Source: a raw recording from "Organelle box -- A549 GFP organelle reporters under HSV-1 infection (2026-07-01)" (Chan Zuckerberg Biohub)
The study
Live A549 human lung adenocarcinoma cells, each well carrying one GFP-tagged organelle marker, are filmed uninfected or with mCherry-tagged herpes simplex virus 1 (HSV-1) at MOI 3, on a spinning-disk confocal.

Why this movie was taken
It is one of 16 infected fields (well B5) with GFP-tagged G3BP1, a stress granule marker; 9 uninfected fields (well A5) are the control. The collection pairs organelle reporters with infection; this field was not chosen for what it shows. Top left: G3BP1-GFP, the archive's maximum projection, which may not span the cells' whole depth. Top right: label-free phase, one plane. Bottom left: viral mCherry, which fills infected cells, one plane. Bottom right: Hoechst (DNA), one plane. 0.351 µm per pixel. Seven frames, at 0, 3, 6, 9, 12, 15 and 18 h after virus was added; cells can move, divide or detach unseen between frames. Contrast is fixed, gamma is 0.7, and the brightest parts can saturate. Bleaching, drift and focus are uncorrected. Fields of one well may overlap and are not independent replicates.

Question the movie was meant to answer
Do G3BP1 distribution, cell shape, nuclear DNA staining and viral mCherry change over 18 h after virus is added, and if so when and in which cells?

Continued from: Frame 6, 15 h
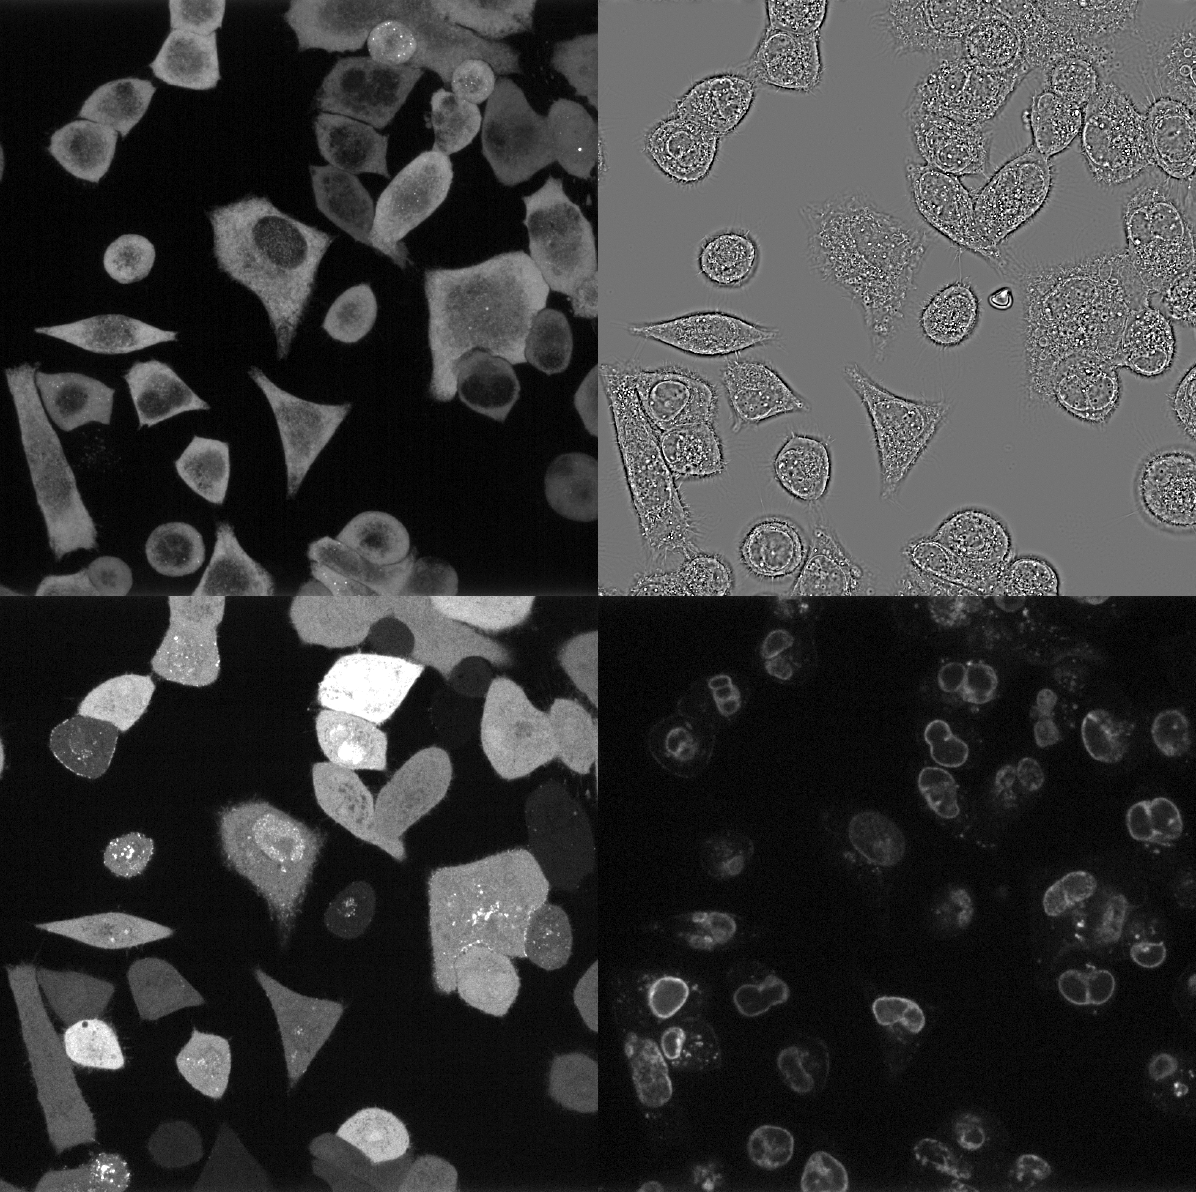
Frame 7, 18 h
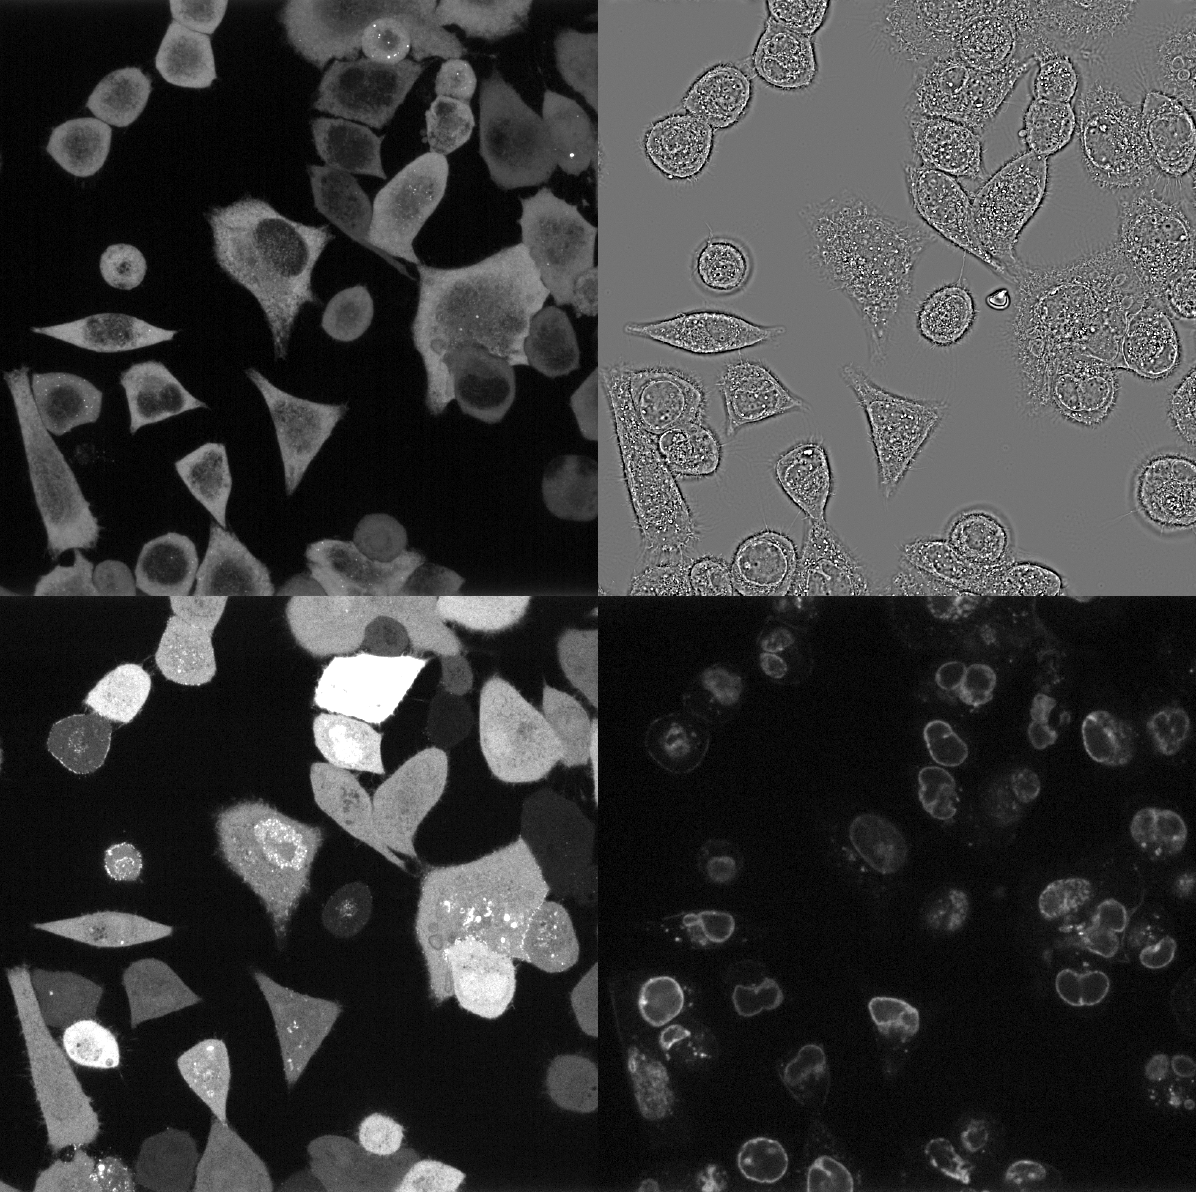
Late infection is still building viral protein, and the laggards are catching up: the angular cell at the lower edge, nearly mCherry-negative at 15 h, is now clearly positive, and the round cell beneath the large flat cell has brightened strongly. A few cells remain weak, including a blebbing one in the crowded group, so damage does not simply track reporter level.

The large cell's mCherry dots have grown, perhaps viral assemblies or lysosomes. Dots persist at its contacts and along the free margins of the lowest chain cell and the isolated round cell, still fitting virus held at the surface in general.

G3BP1 is dimmer in many cells. Uninfected cells kept nearly all of their G3BP1 brightness under the same imaging, so bleaching is an unlikely cause; host shutoff probably contributes, along with the changed cell shape. It remains mostly diffuse, but the top round cell keeps fewer, brighter specks and small specks have appeared in a chain neighbour at the sparse edge and become more numerous in the clearly positive cell that was round at 12 h. Any granule response therefore stays rare and small here, but is not confined to weak expressers. Chromatin rims persist in many nuclei, but a few look mottled again, probably from focus. Most cells remain attached, and the large cell has spread toward the group.

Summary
HSV-1 expresses its genes and copies its DNA in the nucleus, while G3BP1 can condense into stress granules when translation initiation stalls. These A549 cells began spread, with diffuse G3BP1 and no mCherry. By 3 h many were contracting, with only a trace of reporter in two round cells; the main contraction came by 6 h, while uninfected cells kept spreading and dividing. Expression was clear at 6 h, widespread by 9 h, and in nearly all cells by 12 h, though late cells were still rising at 18 h. From 6 h, more nuclei gained a Hoechst rim around a dim centre, probably because replication compartments displaced chromatin (PMC6832731). Some cells respread from 9 h, so rounding was not a one-way step toward death. G3BP1 stayed mostly diffuse, with small specks in a few cells. That fits suppression of granules by vhs and other viral factors (PMC6821131), but an absent trigger would look the same.

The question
Largely answered. Viral mCherry above the uninfected range covers about 18% of cell area at 6 h, 69% at 9 h and 94% at 12 h, with uneven levels at 18 h. Cell-covered area falls from 62% to 38% by 9 h and recovers only to about 45%, whereas uninfected fields fill to over 90%, so contraction goes with infection. Clear chromatin rims rise to about half of measured nuclei at 12–15 h, against at most about one in six in uninfected fields. Hoechst dims faster than in uninfected nuclei, so bleaching or dye loss alone does not explain it. G3BP1 brightness falls by about a third but holds in uninfected cells, pointing to host shutoff or shape change over bleaching. G3BP1 distribution changes little: specks are rare, and nuclear exclusion varies with shape. Infected and control cells were in separate wells, and three-hour gaps could hide transient granules.

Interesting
1. Early expression did not predict high output. The two cells leading at 6 h were overtaken by the uppermost group cell, faint at 9 h and saturated at 15 h. Genome dose or host state may set the rate. Fairly sure of the pattern, unsure of the cause; test with frequent imaging and single-cell genome counts.

2. G3BP1 granules may mark cells where infection is held back. In two other infected fields of this well, some cells with little or no reporter hold clusters of bright G3BP1 granules; two uninfected fields have none. Translation arrest could keep the reporter low, or weak infection could fail to suppress granules. Moderately sure of the pattern, though some granule-bearing cells do express; test with phospho-eIF2α, a second granule marker and PKR loss.

3. mCherry dots line the lowest chain cell's margin from 9 h, and a faint Hoechst outline appears there by 12 h and around several other cells by 15–18 h, but not in the uninfected cells examined. Surface-held virions could explain both, but dye binding to altered membranes could explain the outline. Low confidence; test with unpermeabilised glycoprotein staining, DNase and electron microscopy.

